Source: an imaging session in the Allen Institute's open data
# A motor cortex neuron was given the controls, and the glow around it did part of the driving

One neuron in a mouse's motor cortex was wired to a water port. The brighter the cell glowed, the faster the port slid toward the mouth. The mouse collected water on 95 of 100 completed trials, which looks like mastery of a single cell.

The cells tell a different story. The chosen neuron produced large bursts less often when they could earn water than when the mouse was resting. Meanwhile the population around it surged in most trials, and light from those surges appears to have leaked into the control signal and helped the port along. A separate group of 21 cells repeatedly switched on for tens of seconds, mostly outside the task. All of this comes from one session in one mouse.

## The circuit and the experiment

Layer 2/3 of primary motor cortex is a network of excitatory pyramidal cells and inhibitory interneurons. It receives input from sensory cortex, frontal cortex and thalamus, and passes activity to the deeper cells that command movement. A brain-computer interface tests how selectively an animal can control this network, because the experimenter decides which cell matters. Daie and colleagues (2026, bioRxiv preprint) found that mice doing this task typically raise the activity of that "conditioned neuron" within tens of trials, while most other cells change little.

This mouse was a six-month-old male in its second logged session. Its excitatory neurons made the calcium indicator jGCaMP8s, so a burst of spikes appeared as a transient brightening. One plane, 150 micrometres deep, was imaged 58 times a second and yielded 254 active cell bodies. Between them lies the neuropil, a mesh of axons and dendrites that also glows. Some neuropil light is always mixed into the light from a cell body. A cell's "own" signal below means what remains after that share is removed. Activity given in standard deviations (SD) is scaled to each cell's own fluctuations.

A sound cue opened a 10-second response window in which the port had to advance 13 steps. The mouse then licked for water. In the published protocol, the next trial waits until the conditioned neuron has fallen quiet. The 19-minute task lay between two rest periods and two blocks in which a laser stimulated individual cells. The conditioned neuron predicted port movement better than anything else in the image and led it by 0.5 seconds, matching the apparatus delay that Daie and colleagues report.

## Population surges helped move the port, probably through the neuropil

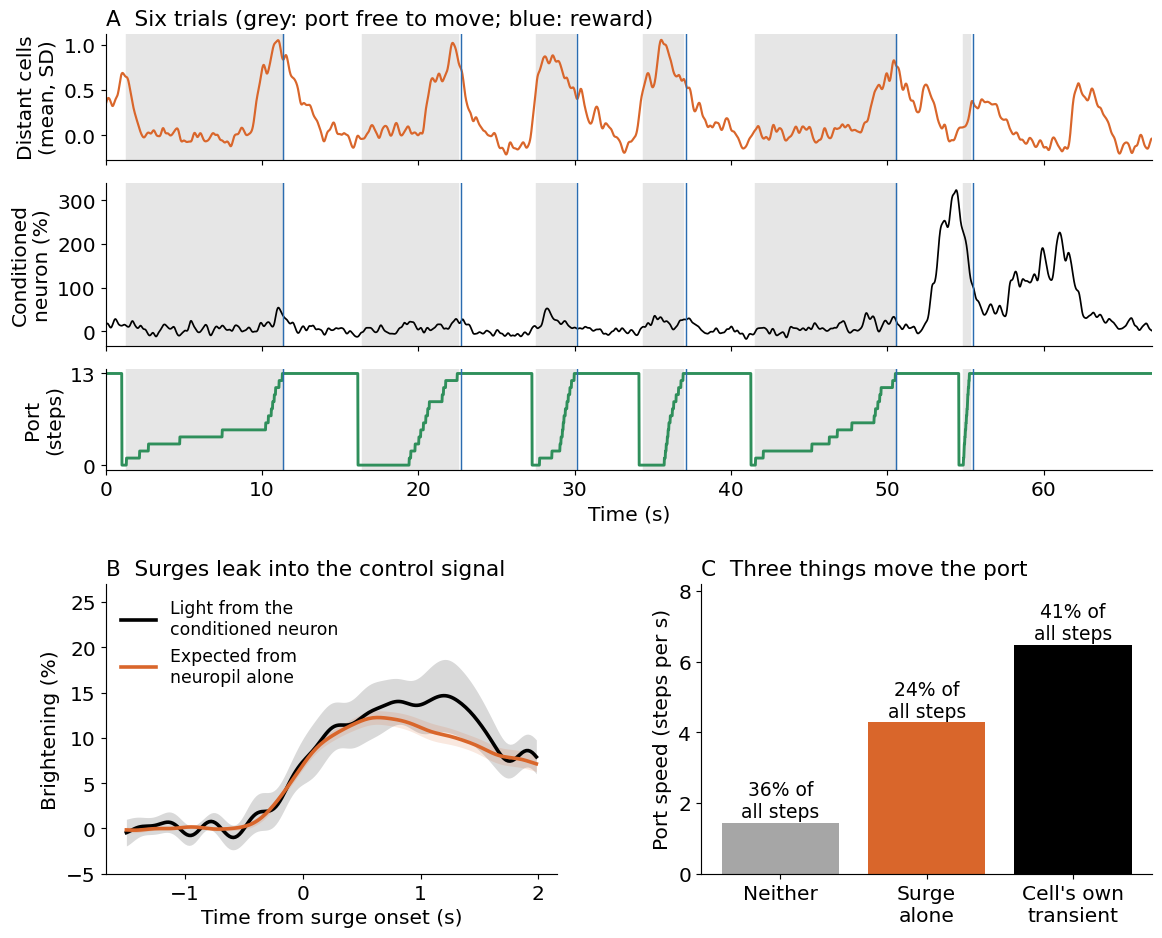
In 77 trials, cells across the whole field became active together. These surges lasted a median of 1.7 seconds, and 75 to 120 cells rose by more than half an SD, depending on how strictly neuropil light is discounted. Surges filled 26% of the time in response windows but only 7 to 8% of rest. Of 87 surges, 38 began by the first second of a trial. The others broke out later, often after seconds of quiet (panel A). They probably accompany body movement or arousal.

Surges were measured only in cells far from the conditioned neuron, yet they predicted what the port did. It advanced 5.1 steps per second just after surge activity and 2.2 at other times. In 45 of the 82 rewarded trials after the control rule had settled, a surge was under way just before the port arrived. Chance timing would give about 16.

The influence probably ran both ways. Mid-trial surges began more than twice as often with the port in the near half of its track, so its approach may have excited the mouse. But the port's main acceleration came afterwards, from about 2 steps per second before a surge to 4.8 half a second or more into it. Surges also doubled its speed while it was still in the far half.

The conditioned neuron barely took part. Its own transients occupied 7% of surge time and 6% of the remaining response time. The light collected from it did rise, by 12%, but the usual allowance for neuropil accounts for 84% of that rise (95% interval, 65 to 115%; panel B). Eight nearly silent patches of tissue close by gained about as much light as the cell did.

The probable mechanism is therefore optical. With the indicator in so many excitatory cells, a surge lights up the mesh around the conditioned neuron, and the interface counts that light as the cell's. A few extra spikes in the cell itself cannot be excluded.

The neuron still mattered. Its transients, taken as brightenings above 25%, gave the fastest movement, and 41% of all steps came during or just around them. Surges without such a transient accompanied 24%. The remaining steps, just over a third, came as a slow creep with neither (panel C). Some steps would have come without the surge: under an estimate of the control rule, neuropil light supplied only about a sixth of the port's travel.

## Rewards were easy to get, and trials did not get faster

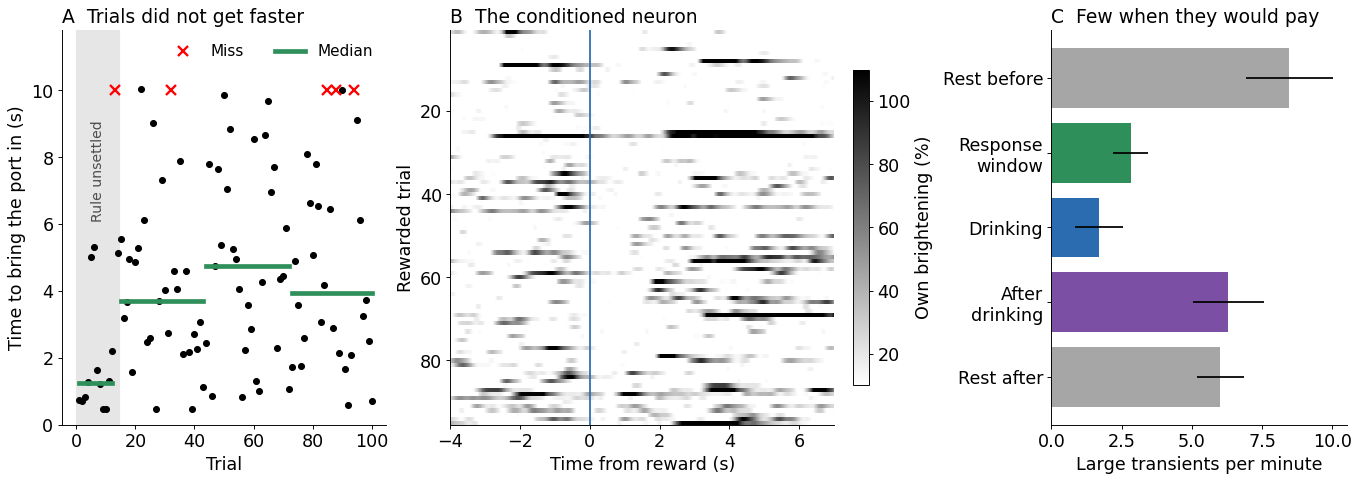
That creep, 1.4 steps per second, is about enough to cover 13 steps in 10 seconds. It probably reflects noise and small fluctuations crossing a low threshold. Success therefore says little about skill. Replayed through the estimated rule, the neuron's signal from the rest after the task would have won 88% of trials, in a median of 5.1 seconds. Its signal from the real trials won 95%, in 4.6 seconds, under the same estimate.

The rule itself appears to have been adjusted early on. A given brightness produced 6.3 steps per second in the first 12 trials, none in trial 13, and 2.7 from trial 15 onward. The median time to bring the port in rose from 1.2 to 4.2 seconds, and then it did not improve: 3.7, 4.7 and 3.9 seconds in successive thirds (panel A).

Some evidence does point toward learning, and the experimenter's note describes the session that way. Over the first 40 trials, the neuron's activity just before the port arrived grew more consistently than that of 98% of cells (rank correlation with trial number 0.36, p = 0.03). This resembles the published result. However, a harder rule itself demands more activity for the port to arrive, and the trend was not reliable from trial 15 to 40 (0.26, p = 0.2) or over the whole task (0.15, p = 0.15).

The route to reward shifted late. A large transient, meaning a brightening above 50%, contributed to 7 of 28 rewards in the first third under the settled rule and to 15 of 27 in the last. Surge-assisted arrivals held up through the middle third, then fell to 9 from an initial 17. Yet about half of the helpful transients were already under way when the window opened, and new ones began in the window no more often in the second half of the task than in the first (2.7 against 3.0 per minute). The neuron became more useful without clearly coming under the control of the cue.

## The conditioned neuron fired most when it could earn nothing

Large transients began 8.5 times a minute in the rest before the task and 6.0 times a minute in the rest after it. In response windows the rate was only 2.8 (panel C above). This is not just because trials start when the cell is quiet. Following comparable quiet moments at rest, it still produced about six a minute.

Around each reward the cell followed a pattern, visible as the pale stripe in panel B. It was nearly silent during drinking, with 1.7 large transients a minute, and rebounded to 6.3 between 1.5 and 4 seconds after the reward. Its ten largest transients in the task all peaked outside the response window, partly because a big burst either ends a trial or postpones the next. Seven of them peaked 3.2 to 4.5 seconds after a reward, and the largest reached 380% above resting brightness.

This late activity grew through the session (rank correlation 0.28, p = 0.01), as it does in the published mice that learn, and it held up the next trial. The shortest wait after a reward was 4 seconds. Thirteen waits exceeded 8 seconds, ten of them in the second half, and the longest lasted 38. Occasionally the timing was lucky: three giant bursts spilled into the next trial and brought the port in within about half a second.

One plausible reading is that this cell prefers a state the mouse enters when it stops working and drinking. It may be inhibited while the task population is active and released afterwards. Interneurons were not imaged, so that is a guess. A poor match to the task may be deliberate, since the published protocol favours active cells with weak trial responses.

## The surrounding cells ran a sequence tied to the mouse's actions

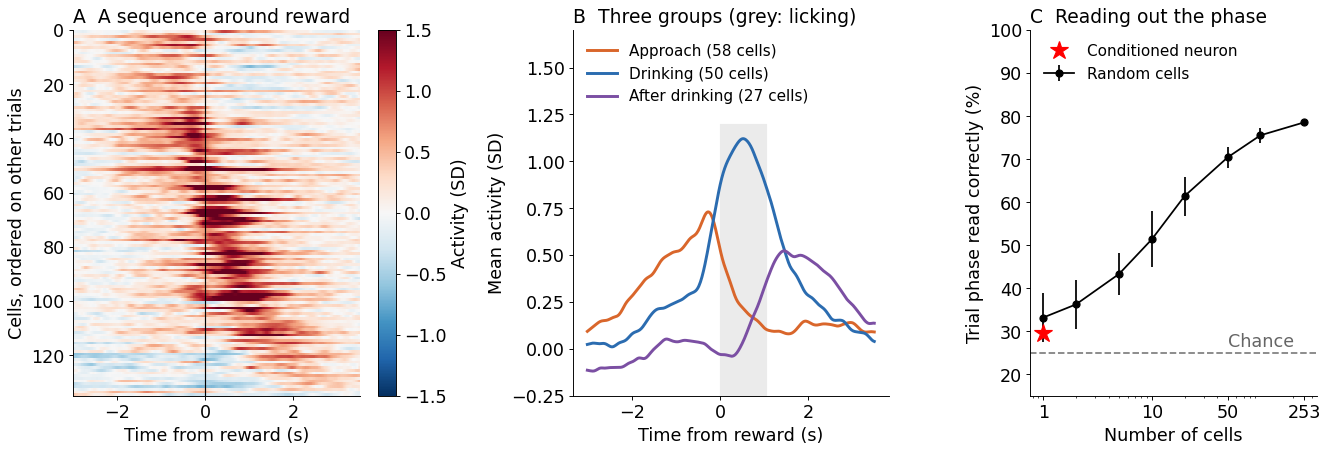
Even with neuropil light subtracted in full, 135 of the 254 cells (53%) were reliably activated in some phase of the trial. The population began to rise about 0.4 seconds before the logged cue. In the published protocol the port withdraws at about that moment, so its sound or touch may be the first signal that a trial is coming.

Around the reward, the cells took turns (panels A and B). Fifty-eight approach cells built up over about two seconds, peaked 0.3 seconds before the rewarded lick, and then dropped sharply. Fifty drinking cells peaked 0.5 seconds after it, in the middle of a lick bout that lasted about one second. Twenty-seven more peaked at 1.4 seconds, after licking had usually stopped.

These groups are divisions of a continuous sequence. Its order repeated between alternate trials (rank correlation 0.61), and a typical cell's peak moved by only 0.2 seconds. Early and late cells were intermingled, with no sign of a wave crossing the field.

In four trials, three of them at the very end, the mouse waited 5 to 13 seconds before licking. The drinking cells did nothing when the port arrived (−0.04 SD) and responded when the mouse finally licked (0.59 SD). They thus seem to follow collecting the water, and not its availability. Later, unrewarded lick bouts drove them about a quarter as strongly as rewarded ones. Those bouts also held only a third as many licks, so water and tongue movement cannot be told apart here.

The likeliest source of the sequence is a chain of movements: straining or shifting posture, preparing the tongue, licking and settling. Only licks were available as a measure of movement, so the other links are conjecture.

## A few cells signalled the trial's phase far better than most

The population distinguished four phases of a trial: waiting, approach, drinking and the aftermath. From one second of activity in trials not used for training, a single random cell identified the phase 33% of the time, against 25% by chance. Ten random cells reached 51%, fifty reached 70%, and all 253 unconditioned cells reached 79% (panel C above).

That slow climb arises because cells were very unequal. The best single cell scored about 60%, and the best five, chosen on separate trials, matched fifty random ones. The conditioned neuron scored 30%, no better than an average neighbour. The neuropil alone did as well as all the cell bodies together, so the phases may reflect broad changes in movement and arousal.

## A separate ensemble switched on for tens of seconds

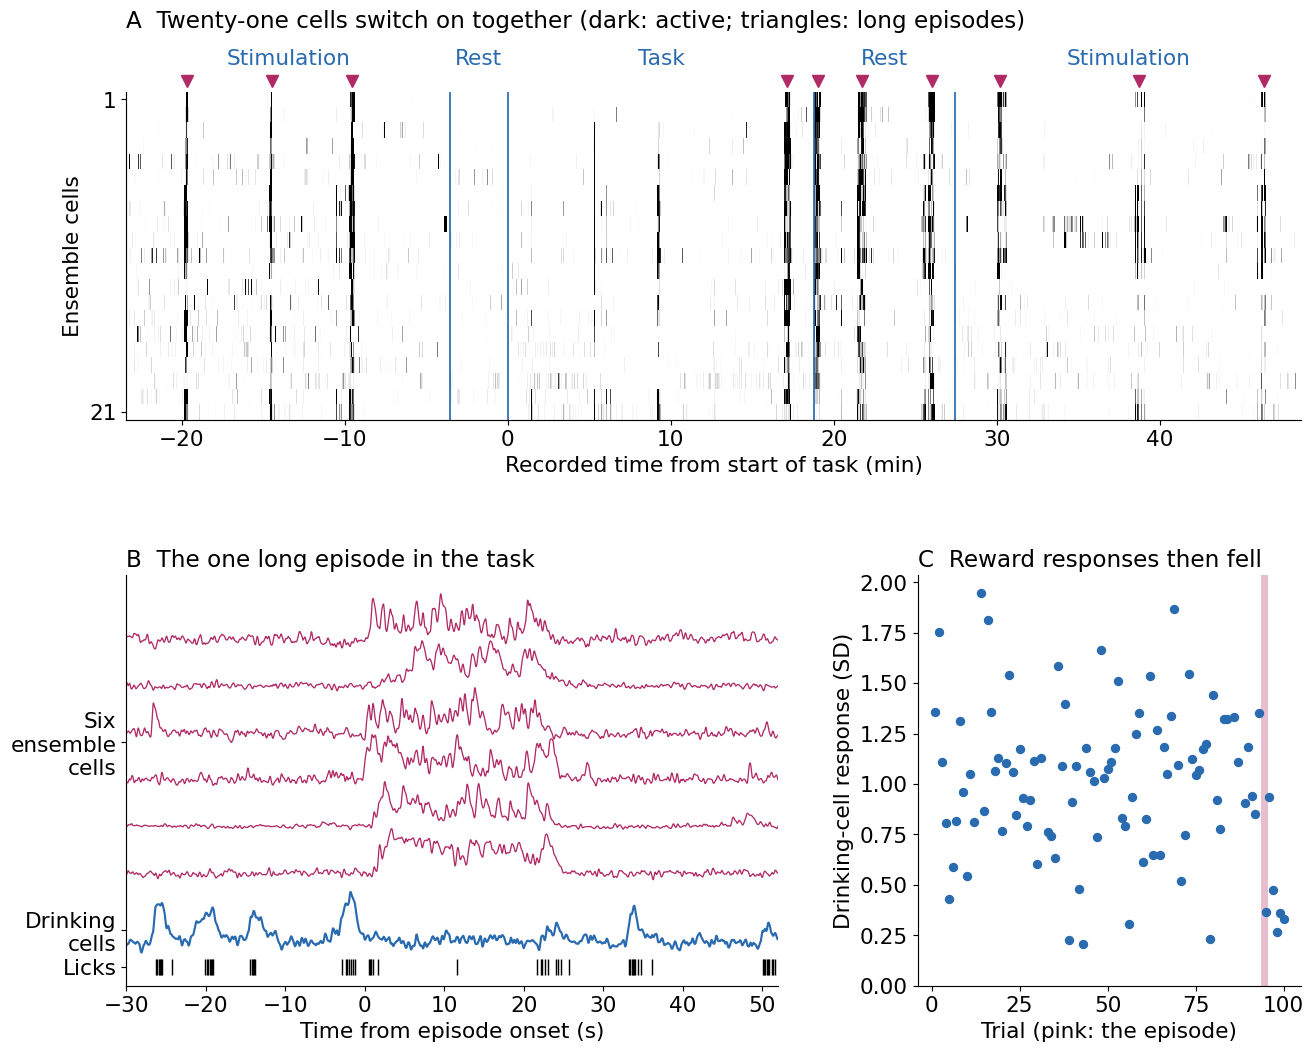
Twenty-one cells, 8% of the population, were quiet most of the time but switched on together in ten long episodes (panel A). Three, lasting 13 to 22 seconds, came in the stimulation block before the task. During the task the cells flared briefly twice and then, 17 minutes in, stayed on for 24 seconds. They did so three more times in the following rest, for 22 to 33 seconds each, and three times in the final stimulation block.

Largely the same cells returned each time. The pattern across the population correlated at 0.68 to 0.92 among the four episodes of task and rest, and the three early episodes matched that pattern at 0.72 to 0.85. The members were scattered over the field and had little to do with the task: at most a third were task-activated, and those weakly. The conditioned neuron was usually quiet during episodes.

A slip of the focal plane can brighten a set of cells together, but these cells behaved like independently firing neurons. They joined at different moments and each produced its own transients (panel B). Within episodes their rapid fluctuations were almost uncorrelated (median 0.04). The neuropil did not brighten as it did in surges.

The long episode in the task coincided with a missed trial, and from then on the mouse seemed to disengage. Surges filled 5% of the remaining response time, against 22% in the preceding 20 trials. On three of the six remaining rewards the mouse waited more than six seconds to lick, something it had done on no earlier trial. The drinking cells' response fell to 0.47 SD, from 1.15 over the previous 20 rewards, although the mouse licked as much as before (6.5 against 6.0 licks; panel C). These cells therefore do not simply count licks. Six trials are few, and a small change of focus could contribute.

A reasonable guess is that the ensemble accompanies a sustained behaviour such as grooming. Waning thirst is not needed to explain it, because it appeared before the task had delivered any water. If the guess is right, this patch of cortex gives that behaviour a largely different set of cells from the ones used to obtain water.

## Stimulating one spot did not start a surge

Could a few cells ignite these collective events? Excitatory neurons here had been given the light-gated channel ChRmine, and a laser was aimed at 50 sites, one at a time, for about 90 milliseconds. Forty-five sites had enough clean repeats both before and after the task.

Stimulation worked. At 25 sites an active cell lay directly under the beam, and 23 of those cells responded in both blocks. Other cells within two cell widths responded in 25 of 61 cases, probably in large part because the light reached them too.

Farther out, the effect reversed. Cells four to eight cell widths away were slightly suppressed, by 0.055 SD of their trial-to-trial variation relative to stimulation elsewhere. This appeared around 38 of the 45 sites, was similar before and after the task, and remained without any neuropil correction. A narrow excitatory centre with a suppressive surround is also known from auditory and parietal cortex (Khoury, Ferrone and Runyan, 2025, Journal of Neuroscience). The usual explanation is that pyramidal cells recruit interneurons, which inhibit their neighbours.

Strong distant excitation was very rare, although effects below half an SD would usually have been missed. Of 11,140 site-and-cell pairs more than four cell widths apart, four showed excitation in both blocks, where about one was expected by chance. Two were strong and spanned more than 20 cell widths. They could be unusually powerful connections, or light striking a distant cell or its branches.

No site shifted the average of the distant population by more than 0.04 SD relative to other sites, whereas a natural surge raised cells by about 0.5 on the same scale. No site reliably excited the conditioned neuron, which was not itself a target. The image was dimmer in the second block, so the comparison gives no sound evidence for or against rewiring.

## What this suggests about the circuit

In this session, layer 2/3 moved among a few collective states: a surge before reward, a sequence through drinking, and a recurring, long-lasting state with its own cells. Local stimulation produced mainly weak inhibition beyond its immediate neighbourhood. These states may be launched by broad input from elsewhere, but briefly driving one or two cells outside the task is too small a push to rule out a local origin.

The interface rewarded anything that brightened one spot, and its threshold was low enough for resting activity to win most trials. With water arriving on 95% of trials, the circuit may have had little reason to single out the chosen neuron. A test would be to subtract neuropil light from the control signal as it is measured and to raise the threshold. If this account is right, surges would stop paying, and any improvement would have to come from the cell itself.

